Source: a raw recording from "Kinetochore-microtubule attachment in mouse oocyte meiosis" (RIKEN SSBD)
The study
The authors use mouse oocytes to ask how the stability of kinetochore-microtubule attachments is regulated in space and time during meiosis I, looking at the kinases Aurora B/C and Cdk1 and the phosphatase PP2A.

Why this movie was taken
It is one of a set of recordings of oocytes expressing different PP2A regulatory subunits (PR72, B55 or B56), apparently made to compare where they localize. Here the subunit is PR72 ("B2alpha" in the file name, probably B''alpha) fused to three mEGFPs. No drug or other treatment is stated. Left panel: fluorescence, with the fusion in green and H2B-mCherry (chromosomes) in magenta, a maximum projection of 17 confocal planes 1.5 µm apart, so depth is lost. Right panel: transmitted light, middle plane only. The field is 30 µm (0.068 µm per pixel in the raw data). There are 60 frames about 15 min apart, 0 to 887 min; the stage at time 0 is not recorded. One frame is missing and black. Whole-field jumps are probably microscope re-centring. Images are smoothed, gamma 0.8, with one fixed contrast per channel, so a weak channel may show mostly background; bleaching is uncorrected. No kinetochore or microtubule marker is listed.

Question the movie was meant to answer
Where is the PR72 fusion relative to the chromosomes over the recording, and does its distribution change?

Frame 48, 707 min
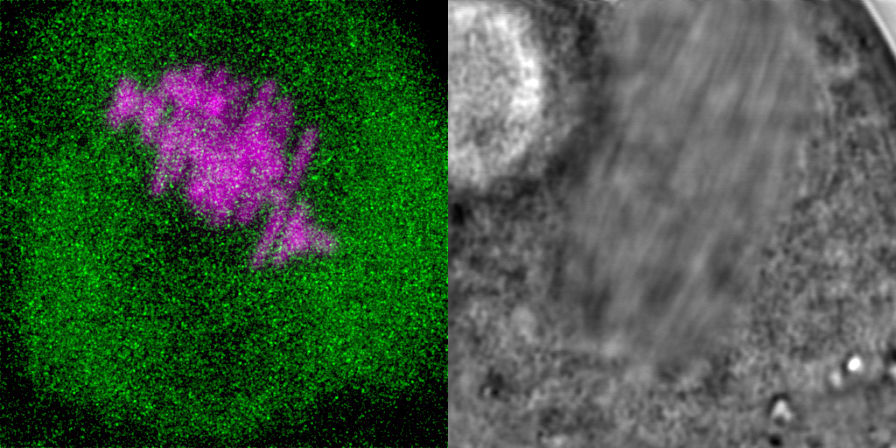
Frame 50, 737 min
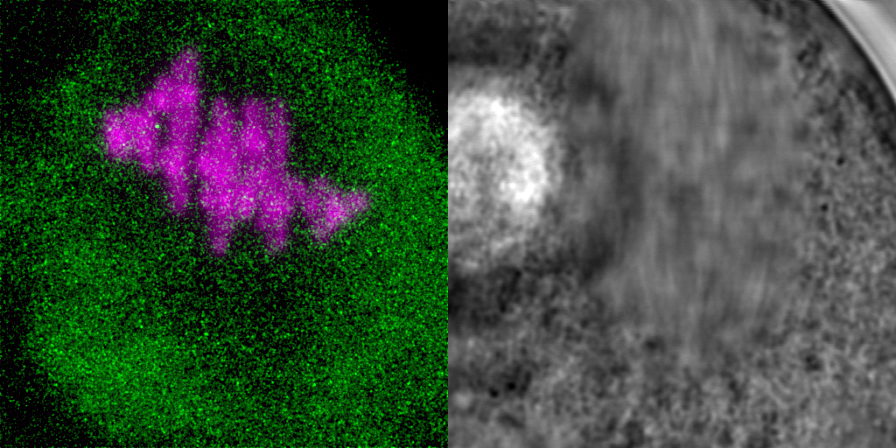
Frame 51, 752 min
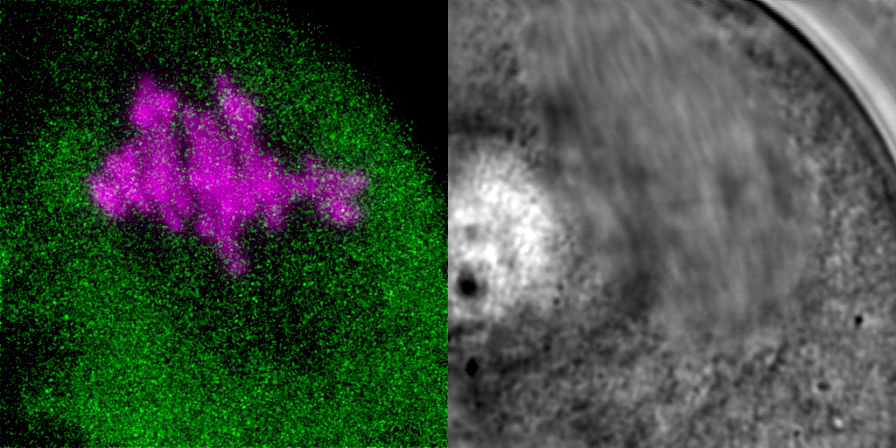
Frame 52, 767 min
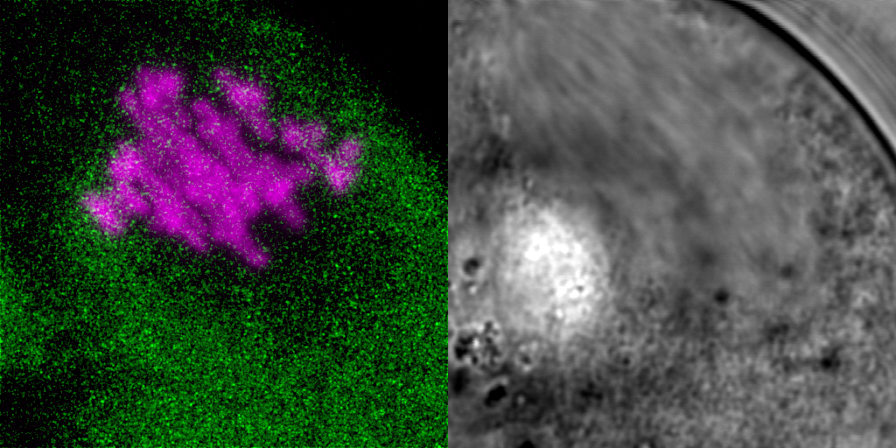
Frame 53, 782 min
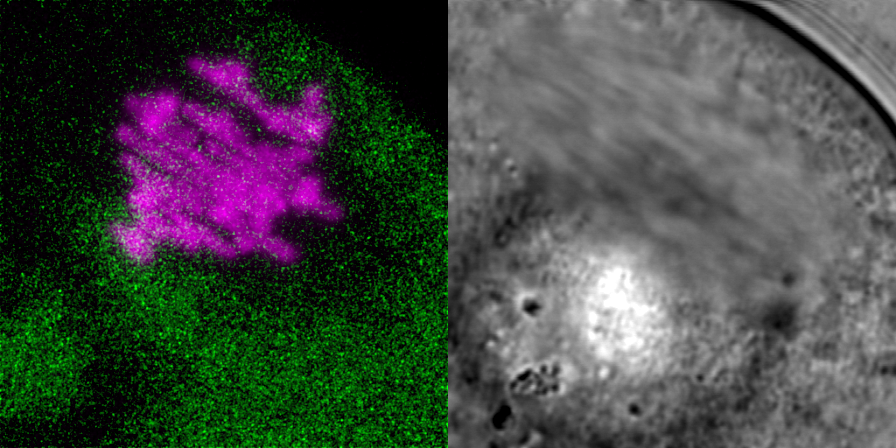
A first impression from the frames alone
The late turn of about 90° is probably internal to the oocyte: the nearest cortex keeps its bearing. In the frames, spindle striations and bivalent rods swing from about 50–65° to about 150–160° between roughly 690 and 812 min, then partly back, and the droplet goes round with them. The cortical arc in transmitted light stays on the same side throughout, with a nearly constant tangent. If the whole oocyte rolled rigidly in the image plane, the bearing from the off-centre chromosomes to the nearest cortex should turn by the same angle. So the notes' option of whole-oocyte rotation looks less likely than an inner mass of spindle, perispindle cytoplasm and droplet turning relative to the cortex. The spindle goes from pointing roughly toward the cortex to lying nearly along it, opposite to the pole-first arrangement usual before polar body extrusion. Actin-driven cytoplasmic flow could do this, but that is a guess. Rolling about a tilted axis and re-centring remain alternatives.

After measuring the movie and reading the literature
Egg spindle turns sideways against the cell edge
In one mouse egg cell still undivided about 14 hours after its nucleus broke down, the image shows the spindle and a droplet beside it turning together by about 80° in 75 minutes while the direction to the nearest cell edge turned only about 30°, although some tilt in depth cannot be excluded.

The test that would settle this, the spindle-to-cortex angle in the z stack, cannot be run here, and granule tracking beside the cortex failed. The claim concerns one oocyte.

A mouse meiosis I spindle normally approaches the cortex pole-first and divides (PMC9993042; PMC6168559). Here the nucleus breaks down between 45 and 60 min, and the chromosomes are still undivided at 887 min. Separation into two sets is visible in four of the other five oocytes and inferred in L10, at about frames 28–35, so this oocyte is delayed or arrested.

The turn in the image is real. Striations and chromosome rods, measured separately, give about 69–71° at frame 48 and 150° at frame 53, then 126–137° at frame 60. The droplet stays 89–105° from the spindle. The spindle had been turning the same way for hours; the late phase is an acceleration.

'The cortex keeps its bearing' is too strong. The fitted normal at the chromosomes turns 32° the same way, 27 to 59°, then returns to 46°. The spindle-to-normal angle still rises from 42 to about 90–100°, by 46–57° depending on window and frame. Rotation of the whole cell in the image plane cannot do that. The return relative to the cortex is only 10–20° and is not claimed.

Projection matters. Fluorescence is a maximum projection, and cortex and striations come from one plane, so a roll about a tilted axis could mimic part of the change. At frame 52 the chromosome footprint becomes larger and rounder and the droplet blurs, which favours some tilt. Rods do not look shorter, which argues against a large one. Re-centring only translates the field; it removes the laboratory position, so cell roll and sliding along the cortex cannot be separated in the shared 32°.

Counts are thin. The relative-turn test was possible in 2 of 6 oocytes and positive in 1. L8 turns fast before dividing, but it is already near parallel, and its relative angle falls from 93 to 76°. Three others hold their angle within about 20–25°, and one turns slowly with no cortex in view.

Seen: a late in-plane turn of spindle and droplet exceeding that of the cortical normal. Inferred: reorientation inside the cell, about 0.65. Untested: cause. The nearest paper opened, PMC6168559, already describes non-perpendicular MI spindles at the cortex; meiosis II spindles that turn or spin and a model with spindle rotation are also in print. What remains is a time course in one oocyte. The source abstract does not mention it; the full paper was not read.

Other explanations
1) Rigid roll about a tilted axis, p about 0.25: footprint growth and droplet blur favour it; rod length, constant droplet distance and sharp cortex speak against it. If chromosomes lie above or below the oocyte's equator, tilt could hide much of the constancy of the true 3D angle. Needs the z stack.
2) Rigid roll about the viewing axis alone, p about 0.05: predicts a constant spindle-normal angle; measured change is 46–57°. It may supply the shared 32°.
3) Re-centring or field jumps, p about 0.02: translation cannot turn striations, chromosomes and droplet together.
4) Normal pole-first reorientation before division, p about 0.03: the turn goes towards parallel and no division follows by 887 min.
Sliding of chromosomes along the curved cortex is compatible with the best explanation and may produce the 32° bearing change.

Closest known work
PMC6168559 (opened), nearest: MI mouse oocytes with cortex-proximal spindles classed as perpendicular or non-perpendicular (θ>10°) at anaphase onset, and a note that some earlier work reported parallel MI spindles before division. Same: non-perpendicular MI spindles near the cortex. Differs: spindles not staying in one orientation through anaphase were excluded from its size and migration analyses, and the passages read show no turn of an undivided spindle. What is left as new is only the time course of such a turn in one oocyte.
PMC8448345 (opened): meiosis II; spindle held parallel, rotates after activation; 10 of 35 Bi-2536-treated spindles spin around the periphery. Differs: meiosis II, after activation.
PMC6959240 (opened): MI migration by FMN2 actin pushing on mitochondria; model includes spindle rotation. Differs: no measured late turn towards parallel in the passages read.
PMC9993042 (opened): MI pole approaches the cortex; MII spindle lies parallel.

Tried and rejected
Not possible: z-stack angle, wide field, actin inhibition. Free-radius cortex fits were unstable (21–37 µm) and replaced by fixed-R RANSAC. Cortical-band granule correlation found no reliable shift although an imposed 3.7° shift was recovered; it says nothing for or against. The low-green zone at bearing about 330–60° in f26–36 was not used as a cortex marker: no membrane visible there and green about 15–18 against 0 outside the cell later. Fits at main f46–47, L8 f28 and B55 f48 failed; L8 f33 is uncertain. A search for a droplet obstructing the spindle found nothing relevant.

